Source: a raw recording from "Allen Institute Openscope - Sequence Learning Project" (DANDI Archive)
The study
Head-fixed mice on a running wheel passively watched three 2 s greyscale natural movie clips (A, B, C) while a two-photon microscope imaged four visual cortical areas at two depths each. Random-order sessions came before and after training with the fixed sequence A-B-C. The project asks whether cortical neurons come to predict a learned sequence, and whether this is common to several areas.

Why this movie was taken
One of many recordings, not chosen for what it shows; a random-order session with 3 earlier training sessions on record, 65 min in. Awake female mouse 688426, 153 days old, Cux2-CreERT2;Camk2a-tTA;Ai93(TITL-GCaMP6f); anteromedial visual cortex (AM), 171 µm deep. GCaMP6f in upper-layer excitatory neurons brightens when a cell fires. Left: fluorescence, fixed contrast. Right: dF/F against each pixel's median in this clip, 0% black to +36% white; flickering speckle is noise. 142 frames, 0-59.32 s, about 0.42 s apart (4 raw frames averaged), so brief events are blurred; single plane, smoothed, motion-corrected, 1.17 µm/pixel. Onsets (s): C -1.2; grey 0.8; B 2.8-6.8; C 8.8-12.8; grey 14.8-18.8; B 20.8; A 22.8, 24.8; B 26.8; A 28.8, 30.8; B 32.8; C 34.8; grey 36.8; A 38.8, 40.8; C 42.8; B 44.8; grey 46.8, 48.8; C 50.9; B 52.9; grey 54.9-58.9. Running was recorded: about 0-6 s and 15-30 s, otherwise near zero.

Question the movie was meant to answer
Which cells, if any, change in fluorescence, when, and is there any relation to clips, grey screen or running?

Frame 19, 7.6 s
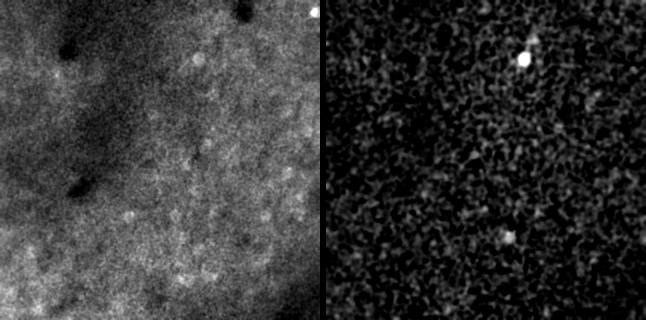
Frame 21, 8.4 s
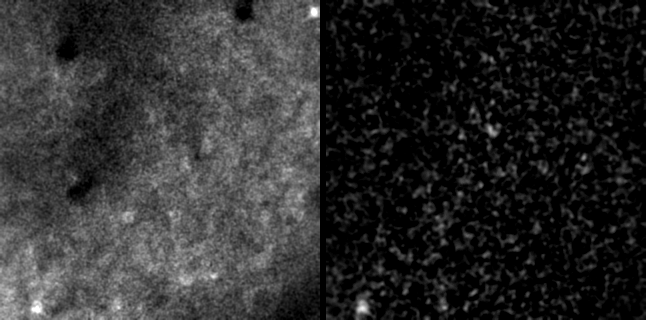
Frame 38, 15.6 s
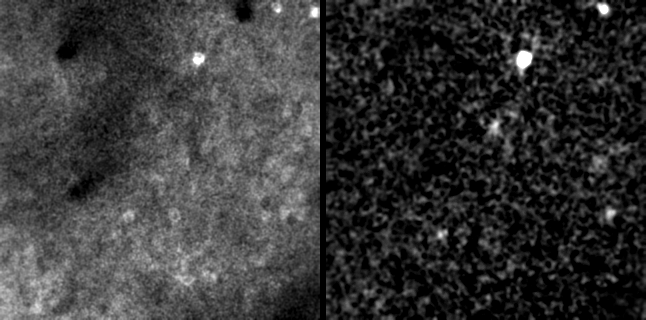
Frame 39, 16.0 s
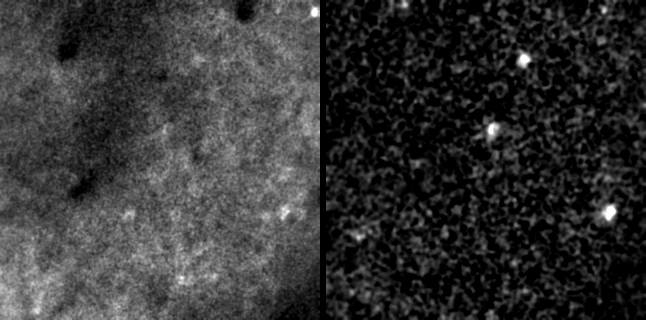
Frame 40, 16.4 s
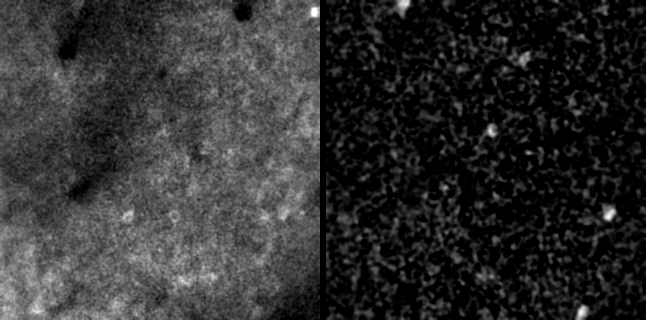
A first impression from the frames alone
A central neuron fires at the same point of the 2 s presentation cycle, whatever is on the screen. Seen: the noted bursts of this cell, set against the onset list, fall about 1.1-1.5 s into a 2 s slot: 2.1 s (grey), 8.0 (B), 21.9-22.3 (B), 32.0 (A), 34.1 (B), 42.1 (A, weaker) and 58.1 s (grey). The burst around 16.0 s (grey) is strongest at 1.2 s, though it is already rising at 0.8 s. The slot beginning at 56.9 s is grey after grey, so no image change marks its start. Most slots contain no burst, and no clear burst falls in a C slot, although unnamed central cells at 9.3 and 44.2 s leave that open. Inference: if real, this is elapsed-time or rhythm-entrained firing rather than selectivity for image content, which clip-by-clip analysis could miss. A shift test using multiples of 2 s would also leave it intact. Reservations: few events, a phase noticed afterwards, 0.42 s sampling, and a burst list that may be incomplete.

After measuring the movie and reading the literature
Timer-like neuron is probably a clip-label error
A mouse visual neuron that seemed to fire at a set moment of every 2-second slot, whatever was on screen, is best explained as firing to one movie clip, because the clip labels listed for this recording appear to be about 22 seconds out of step with the images.

The test that would settle this, checking the stimulus table against raw synchronisation signals or the whole session, could not be run here. What follows rests on one-minute excerpts.

A neuron in area AM was reported to fire about 1.1-1.5 s into the 2 s slot whatever was shown, grey included. Its firing and timing are real: 9 of 9 events have fitted onsets at 0.99-1.42 s, and the best period is 2.004 s. Two of these the first reader missed; the weak one at 42.1 s is not this cell.

The reading as elapsed-time or entrained firing is not supported. Several cells here looked content-independent, yet same-clip agreement was no higher than different-clip agreement, unlike in two other mice. That suggested wrong clip labels, so I slid the labels against the activity. Delayed by 11 slots, 22 s, the target fires in 5 of 5 testable C slots and 0 of 14 others; chance at any shift is 0.2%. A second cell becomes 6 of 6 B slots. Over all active cells the best shift is +11 here (46 cells, z 5.4) and in a movie of the same mouse and age (64 cells, z 5.0), where shift zero shows nothing. Two other mice give zero shift (z 8.5, 12.2). In the second movie a soma at the same place is clear in 4 of 5 shifted C slots.

Some measurements go the other way. Leaving out the three strongest cells, +11 stays best here but weakly (p 0.038), and in the second movie +15 narrowly beats it (3.81 against 3.75). Only 6 of 26 and 7 of 23 cells are individually selective at +11, fewer than in the well-aligned mice. Two cells do not match, and running did not show a common shift. The first 21 s, with four of the nine events, cannot be tested.

The best account is a fixed offset between listed labels and imaging in these two excerpts, at 3 and 65 min. Because slots are equal and contiguous, a whole-slot error keeps the phase and scrambles clip identity, turning a clip-selective neuron into an apparent clock. Preparation of the excerpts could itself have caused it: frame rates check out, but a fixed start error is not excluded. Averaging four frames blurs events but cannot create a 22 s shift. Which stream is late, why, and the sub-slot offset are untested.

The nearest paper opened, PMC8397750, reports precise sparse episodes within movies in V1, so the biology is ordinary. What is left is a caution: stimulus relations read from this mouse's session with the listed onsets need an alignment check.

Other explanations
1. True elapsed-time or rhythm-entrained firing, about 0.03. For: 9 of 9 onsets in one phase window, including listed grey after grey; cells agree in phase across listed contents in both movies of this mouse. Against: it does not say which slots fire, whereas the shifted C labels sort all 19 testable slots; two other mice show little or no locking across different clips (mean cos 0.07, p 0.063; 0.01, p 0.48) but clear locking for the same clip (0.23, 0.44).

2. A 2 s cycle in the display, such as a sync square (recalled, not tested), about 0.02. It would run through grey. Against: as rival 1, and preferred phases differ between cells (about 0.4, 0.6, 1.3, 1.95 s).

3. A B-selective cell plus spontaneous events, about 0.01. Four events fall in listed B slots, but 4 of 8 listed B slots are silent and the other 5 events share the phase.

4. Chance, about 0.01. Against: family-wise p 0.002 or less, and +11 also being the best shift for all cells together in a second movie.

5. Motion, brightness or neuropil artefact, under 0.01: soma-limited signal, small neuropil change.

6. A real 22 s memory of the clips: negligible (inference).

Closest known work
Nearest: PMC8397750 (opened by keyword). Mouse V1 neurons respond to repeated movie clips in sparse episodes at precise movie times. Same: brief firing at a fixed clip time, with variable strength. Differs: V1, GCaMP6s, over weeks. Nothing biological is left as new; what remains is the suspected label offset in this recording.

PMC10849505 (opened by keyword): V1 layer 2/3 sequence learning, activity at the time of omitted items and temporally specific activity in grey periods. Resembles the first reader's idea, but with short grating sequences.

PMC13496207 (opened in part): passive elapsed-time signals in visual and parietal cortex arise from stimulus-evoked dynamics; these are ramps after a brief stimulus.

PMC5747522 (not opened, abstract): pigeon thalamus keeps an entrained rhythm after periodic light.

No paper on a timing offset in this dataset was found.

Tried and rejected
- Rotating the trace against a phase-binned variance measure: ranked 83 of 142, but uninformative, since rotation keeps periodicity and only moves the phase. Replaced by jitter and a period scan.
- Cross-content phase agreement looked like strong support for content-independent timing (mean cos 0.41 here, 0.32 in rec_16015432). Set aside because same-clip agreement was no higher (0.20, 0.12), unlike other mice, and cells shared slots. It was not restricted to events far apart in time.
- Same cell in the training movie seven days earlier: at most weak activity at the registered place.
- Running against brightness, frame difference and population activity: inconclusive. Population activity peaks at +25 s (r 0.37) in the main movie but at 0 s (r 0.40) in rec_16015432, which speaks against a running trace shifted the same way in both.
- Fixed-order movies: no sharp shift peak, as expected for a cyclic order.
- Frame-rate or index slip in the excerpting: raw frame index times frame interval gives the stated minute in all six movies, so no rate error, but minutes are too coarse to exclude a 22 s fixed start error.

